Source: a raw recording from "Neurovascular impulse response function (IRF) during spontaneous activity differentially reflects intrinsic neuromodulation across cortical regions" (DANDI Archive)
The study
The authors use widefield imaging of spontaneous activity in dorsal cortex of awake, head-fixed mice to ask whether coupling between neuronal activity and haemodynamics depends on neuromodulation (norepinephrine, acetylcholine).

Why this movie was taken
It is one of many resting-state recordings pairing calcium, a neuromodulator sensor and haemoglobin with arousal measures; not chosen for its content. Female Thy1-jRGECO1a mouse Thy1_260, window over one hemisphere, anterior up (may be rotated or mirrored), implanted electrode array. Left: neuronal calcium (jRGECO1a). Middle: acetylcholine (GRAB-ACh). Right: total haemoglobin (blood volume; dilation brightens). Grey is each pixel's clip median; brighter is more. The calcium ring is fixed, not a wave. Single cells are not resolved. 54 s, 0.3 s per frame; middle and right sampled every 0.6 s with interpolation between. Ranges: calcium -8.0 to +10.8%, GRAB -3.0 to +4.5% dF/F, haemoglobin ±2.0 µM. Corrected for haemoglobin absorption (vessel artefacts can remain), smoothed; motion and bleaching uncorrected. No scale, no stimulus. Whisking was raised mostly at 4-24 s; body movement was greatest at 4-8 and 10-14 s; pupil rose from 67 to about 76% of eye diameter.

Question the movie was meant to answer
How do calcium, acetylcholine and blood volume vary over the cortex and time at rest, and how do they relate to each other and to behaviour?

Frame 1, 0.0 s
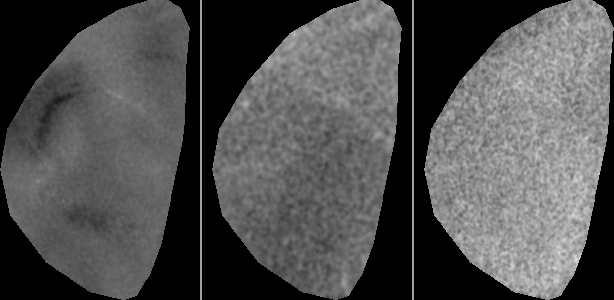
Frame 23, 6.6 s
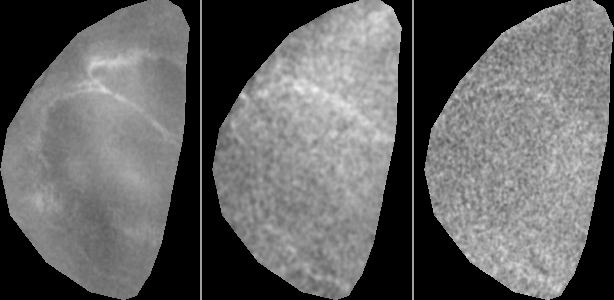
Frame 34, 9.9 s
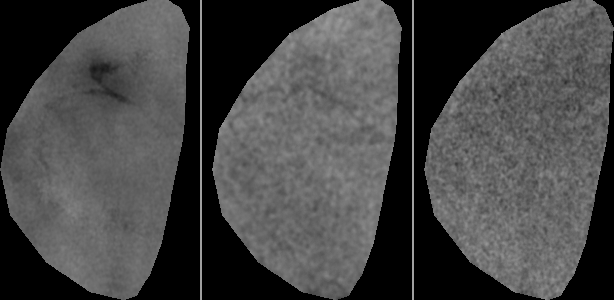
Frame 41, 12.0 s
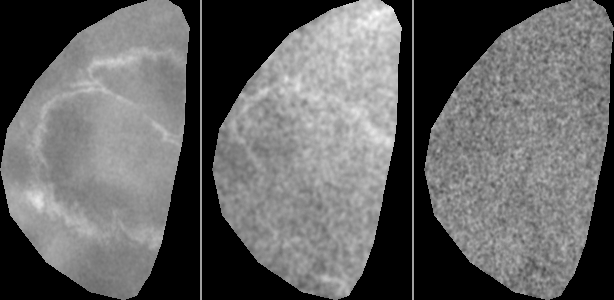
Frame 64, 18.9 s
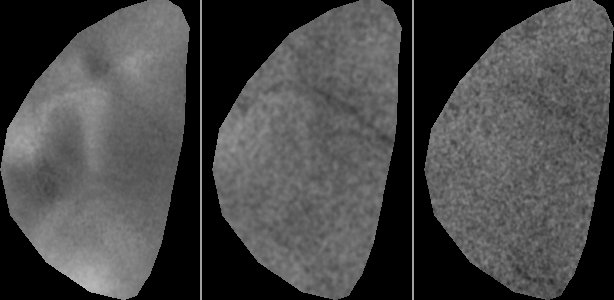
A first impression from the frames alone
The relation of excitatory activity to later blood volume reverses between the whisking half and the later half. Seen: the largest window-wide calcium rise (12.6-12.9 s) is followed by low blood volume, whereas the posterior burst at 36.9-37.8 s is followed within about 1 s by the largest posterior filling. The earlier analysis gave r about -0.5 at 1.2 s in the first 27 s and about +0.7 in the last 27 s. Known: noradrenergic tone can constrict cortical arterioles, and neuronal activity dilates them. Inference: arousal may add a fast constriction that outweighs local dilation, so a fixed haemodynamic response would get the sign wrong in one state. Other explanations are different burst shape and location (global versus posterior), movement, and imperfect haemoglobin correction. This is close to the question the study asks, so the direction is less surprising than the full sign change inside one minute.

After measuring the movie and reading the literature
Arousal bursts mask, not reverse, blood-flow coupling
In one mouse, blood volume across the window fell around all six bursts of brain activity that came with a large acetylcholine-sensor signal, against three of seven bursts without it, yet in both states the more active patches of cortex still gained relatively more blood about a second later.

Missing tests first: this mouse has no norepinephrine sensor or receptor block, motion could not be registered, and only 54-s excerpts were available. The burst rule described below holds in one mouse and failed in others.

Blood volume normally rises about a second after local cortical activity. Here the window-averaged relation is negative in the whisking half (r -0.50 at 1.2 s) and positive later (+0.35); posteriorly -0.24 and +0.61. It survives dropping any burst and excluding the bright ring, with p about 0.01-0.02 uncorrected. Opposite-signed halves occur in four of six movies, however, so the split alone is weak evidence.

Relative local coupling does not reverse. With the shared component removed, each patch's calcium predicts its own later blood volume in both halves (0.42, 0.49; 101 of 101 blocks positive; crossed-half control 0.00), within whisking bouts alone (0.43 and 0.41 in the two movies), after removing delayed copies of the shared signal, and with uninterpolated samples. Both halves of all five other movies agree, weakly in one. Whether local gain is equal is unsettled: one estimate matches, another is larger in the quiet half.

A second movie of this mouse starts quiet, and the global sign follows: +0.51, then -0.43 in the whisking half. Across both, 6 of 6 bursts with a large acetylcholine-sensor rise were followed by a fall, against 3 of 7 without (0 of 4000 shifts as extreme). Posterior bursts of similar size went opposite ways. A fixed calcium-plus-sensor model carries between the two movies (0.80, 0.71), and calcium alone does not.

Against this: in other mice only 3 of 7 high-sensor bursts fell; pupil did not separate the halves; the joint model sometimes failed between halves; partial calcium coupling was near zero in the whisking half; local maps matched weakly in the three main arousal bursts; and falls shrink to -0.06 to -0.24 uM when measured from the calcium peak, so much of the fall comes before it.

Best reading (about 65%, this mouse): an arousal-linked window-wide fall added to ordinary local filling. Noradrenergic constriction is untested; pressure or breathing could do the same. Window averaging exposes the negative sign and hides the local relation.

The dataset's abstract already says the calcium response function fails at high arousal and that norepinephrine with its vasoconstriction repairs it; Pisauro 2016 (PMC4922613) already split haemodynamics into local and arousal-linked global parts. What may remain is the calcium-based evidence that only the shared part changes sign, unverified against the full paper.

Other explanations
1. True reversal of the local kernel (8%). For: raw r and raw matched-burst responses change sign, and partial coupling is near 0 in main H1. Against: relative local coupling is positive in both halves and within whisking bouts. A local kernel inverted for shared activity only would be indistinguishable from the two-driver reading.

2. Burst geometry only (5%). For: H1 bursts are global, H2 posterior. Against: opposite responses at matched posterior size.

3. Imperfect haemoglobin correction or motion (12%). For: vessel lines brighten in calcium and sensor while HbT falls; zero-lag sensor-HbT differs in sign between mice. Against: trough at 0.9 s in H1, ring exclusion, transfer with delayed sensor only, though weaker (0.57-0.58). Motion-linked illumination not testable here.

4. Chance sign wander with about 6-s vasomotion (10%). For: 4 of 6 movies have opposite-signed halves of at least 0.25 each. Against: same-mouse replication and the event shift test.

5. Blood pressure, breathing or intracranial pressure during movement instead of norepinephrine: not excluded; competes only on the cause of the shared fall.

Could processing make it? Window averaging does make the negative sign visible while hiding the local relation; that is part of the finding. Widefield averages over depth and cell types. Clip-median subtraction cannot alter a correlation. Interpolation does not cause the local result (0.6-s samples). The 54-s excerpt and 0.6-s sampling (possible aliasing of pulse) could exaggerate the split.

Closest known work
Nearest overall: the source abstract (dandiset 001543 record, opened). Same question and explanation; it states no sign flip and no local/global split.

Nearest paper opened: PMC4922613 Pisauro 2016 (passages read). Mouse cortical haemodynamics are a local plus a global component, the global one tied to pupil, with a noradrenergic contribution suggested. Differs: no simultaneous calcium, visual stimulation, no sign test. Left as new after it: calcium-based evidence that the relative local response keeps its sign while the shared one changes, in one mouse.

- PMC11209646 (passages read): prefrontal haemodynamics negative while voltage is positive with arousal; cites earlier CBV falls with rising spiking in frontal cortex; discusses NE. Regional, voltage, no neuromodulator sensor.
- PMC10352318 Gheres 2023 (passages read): apparently inverted neonatal responses are arousal constriction masking normal coupling. Neonates, stimulation, sleep-wake.
- PMC10592480 (passages read): widefield calcium and HbT; positive coupling in almost all regions, a contrast.
- PMC12516802 (review, passages read): NE constriction redistributing flow to active areas.
- PMC7758068: abstract only, not opened.

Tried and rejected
- One event makes the sign change: no, drop-one test.
- Fixed ring or vessels make it: no, exclusion.
- Local coupling is a by-product of mean removal, block-specific delay or interpolation: no.
- Burst region or size alone: no, matched posterior bursts differ.
- Pupil explains it: no.
- General whisking or sensor rule across mice: not supported; event r(sensor, HbT change) 0.03, -0.27, +0.41, -0.53 in the four other mice, high-sensor falls 3 of 7.
- NE movie as proof of constriction: zero-lag r -0.72, but local sensor-HbT is -0.5 where ACh mice with bilateral windows give +0.4 to +0.6, so optical residue is not separable; not used.
- Missing and not possible here: full-session kernels, motion correction, adrenergic block, NE sensor in this mouse.

